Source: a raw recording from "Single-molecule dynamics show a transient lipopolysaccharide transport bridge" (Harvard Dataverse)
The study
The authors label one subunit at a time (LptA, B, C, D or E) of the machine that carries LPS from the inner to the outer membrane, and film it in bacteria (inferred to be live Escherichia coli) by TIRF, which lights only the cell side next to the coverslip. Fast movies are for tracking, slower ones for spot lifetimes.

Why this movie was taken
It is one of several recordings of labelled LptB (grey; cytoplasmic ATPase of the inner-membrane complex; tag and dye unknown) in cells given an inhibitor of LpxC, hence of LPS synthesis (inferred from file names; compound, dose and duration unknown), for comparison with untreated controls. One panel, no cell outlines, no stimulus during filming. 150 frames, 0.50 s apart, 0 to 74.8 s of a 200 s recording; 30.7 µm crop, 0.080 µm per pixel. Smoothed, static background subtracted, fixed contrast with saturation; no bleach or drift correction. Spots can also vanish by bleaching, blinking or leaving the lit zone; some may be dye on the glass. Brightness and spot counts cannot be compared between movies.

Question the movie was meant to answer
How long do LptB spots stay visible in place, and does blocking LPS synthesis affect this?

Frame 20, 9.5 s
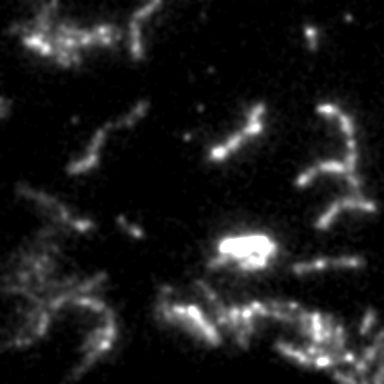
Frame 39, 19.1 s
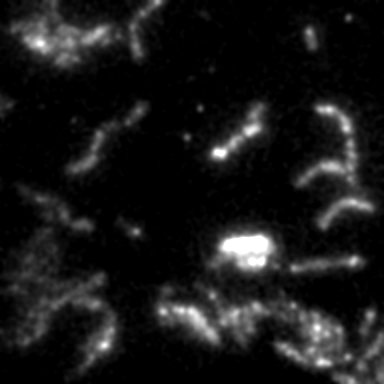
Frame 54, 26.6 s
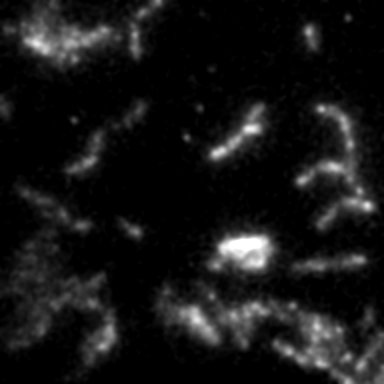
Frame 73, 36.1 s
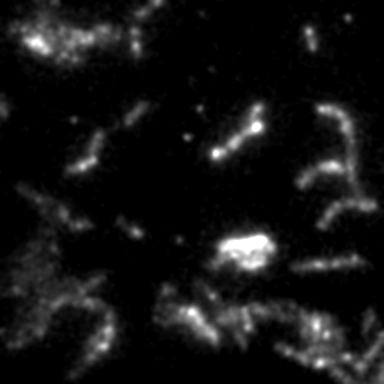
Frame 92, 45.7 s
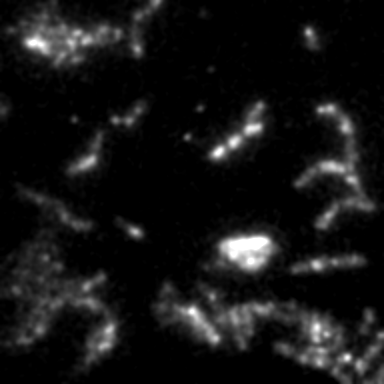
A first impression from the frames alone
A single compact spot stays put for about 47 s, then is gone between 48.7 and 51.2 s. In nearly every close-up panel from 2.0 to 48.7 s a small spot lies at the same place, to within about 0.1 µm by eye. It is absent at 51.2 s and afterwards, although the faint streak beside it is still visible. This is longer than the roughly 15 s stationary sightings quoted in the summary, and the spot is not in a crowded region. Inference: it could be one LptB complex held in a dim cell, as a bridged complex would be, despite LpxC inhibition. A dye on the glass touching that cell is the main alternative.

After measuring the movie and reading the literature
A motionless dot goes dark after 49 seconds
One dot over a faint bacterium stayed still for at least 49 seconds and then went dark in a single step, much as dots on bare glass in the same movie do, so it cannot be taken as evidence that the labelled protein was held in place.

What cannot be tested comes first. There is no cell outline, no unlabelled-strain control for stray dye and no change of illumination, so this movie cannot show whether the spot is LptB, or whether it bleached or let go.

LptB is the ATPase of the inner-membrane machine that exports LPS. A complex bridged to the outer membrane should give a still, lasting spot. The reader found one candidate in inhibitor-treated cells, and it is there: present from frame 1, no frame below half its mean in frames 5-99, half amplitude in frame 100, then not seen for the remaining 25 s. It shows one level, one step, no diffusion, and no shift before loss. A faint streak continues beneath it.

Dots on bare glass explain most of this. The candidate's brightness (94) falls among four of them (68-108), and it follows the same slow drift. Across three movies, 10 of 16 off-cell dots present at the start lasted at least 49.5 s and 9 of 16 ended within the film. A 49 s life ending in a step is therefore ordinary for an immobile dye.

Evidence against glass is weaker but real. The candidate jitters slightly more than the dots; pasting real dots onto the streak reproduces part, not all, of the excess. It lies on a cell, although about four chance overlaps are expected in this field.

Repeats were fewer than I first reported. Of 15 other one-step on-cell spots checked, 7 are saturated in a third or more of frames and 4 move more. Four remain, lasting 17-34 s: one in this movie, two in another treated movie, one in an untreated movie. So one untreated case shows that a still, one-step spot does not require the inhibitor; it does not show that the inhibitor has no effect. None of the four lasted 49 s.

Bleaching is the likelier ending, about 75%. No new spot appears on the streak and the rest of the cell does not brighten, but that flux is noisy and fast diffusion would be missed.

Processing could not create the step: nearby dots are unchanged at that frame and there is no saturation. Smoothing and enlargement do make any point compact. Background subtraction leaves little noise off-cell, which may flatter the glass dots' jitter. The 75 s excerpt hides any later return, and the start is cut off.

The nearest opened paper, PMC8727689, reports LptA and LptD loss under LpxC inhibition and infers bridge disassembly. The source paper was unreadable. One spot of unproven identity adds nothing firm to either: observation confirmed, bridged-complex reading undecided.

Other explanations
1. Dye on glass beneath or touching the cell, about 55%. For: brightness, single step, co-drift, and 10 of 16 off-cell dots lasting as long; about 4.4 bright dots expected by chance over this field's 442 um2 of cells. Against: slightly larger jitter; chance overlap with this particular small cell is low, though it was picked from many.
2. Labelled LptB held still in the cell (bridged, aggregated, or a dead cell), about 35-40%. For: position on the streak; on-cell one-step spots exist in an untreated movie with no bright off-cell dots at the start (1 strict case). Against: 0 of 4 strict on-cell comparators last as long.
3. Independently, the ending was release or departure from the lit zone, about 20-25%. Against: no shift beforehand; rest-of-cell flux does not rise (changes -261 and -1,692 after trend extrapolation). But its mean drop at the step (3,110) is within the ordinary range (mean 2,257, s.d. 1,020, max 3,861), so this is inconclusive.
4. A cluster, under 5%: one step. LptB is a dimer by established knowledge; the partner could be dark.
5. Focus, splice or saturation artefact: no support; nearby dots do not change at frame 100.

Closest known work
Nearest opened: PMC8727689 (passages). LpxC inhibitor LPC-058 in E. coli causes LptA and LptD degradation, from which the authors infer bridge disassembly. Same perturbation; western blots, no LptB spots or dwell times. Left as new here: only one stationary spot of unproven identity, which neither supports nor contradicts it.
PMC10842706 (source): attempted, not readable.
PMC10794137 (passages): LptB2FG structures with LPS and an antibiotic; no live-cell lifetimes in passages read.
PMC11458178 (passages): spectroscopy of LptB2FG(C); cites the source; no live dwell times in passages read.
PMC13742822: opened, no match.
PMC11701368, abstract only: photobleaching limits tracking with permanent labels.
PMC10875188, abstract only: counting photobleaching steps is well established.

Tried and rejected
- Gaps between panels: none.
- Jitter as glass/cell discriminator: the candidate is noisier than glass dots (MSD 0.0026 versus 0.0014-0.0022). Real dots pasted onto the later, dimmer streak also became noisier (short-lag MSD 0.0018-0.0022 versus 0.0010-0.0015 alone), explaining part of the excess, not all.
- Flux balance for release: inconclusive. Search for a new spot on the streak: none, but blind to fast diffusion.
- My first draft claimed on-cell repeats up to 48 s in 3 of 5 movies. Saturation and motion checks removed most, including the 48 s and 43 s ones.
- Treated versus untreated one-step counts (12, 6, 1, 12 versus 31, 30) not interpreted: contrast and density differ.
- Searches for the source text and for glass-dye literature: no direct match.

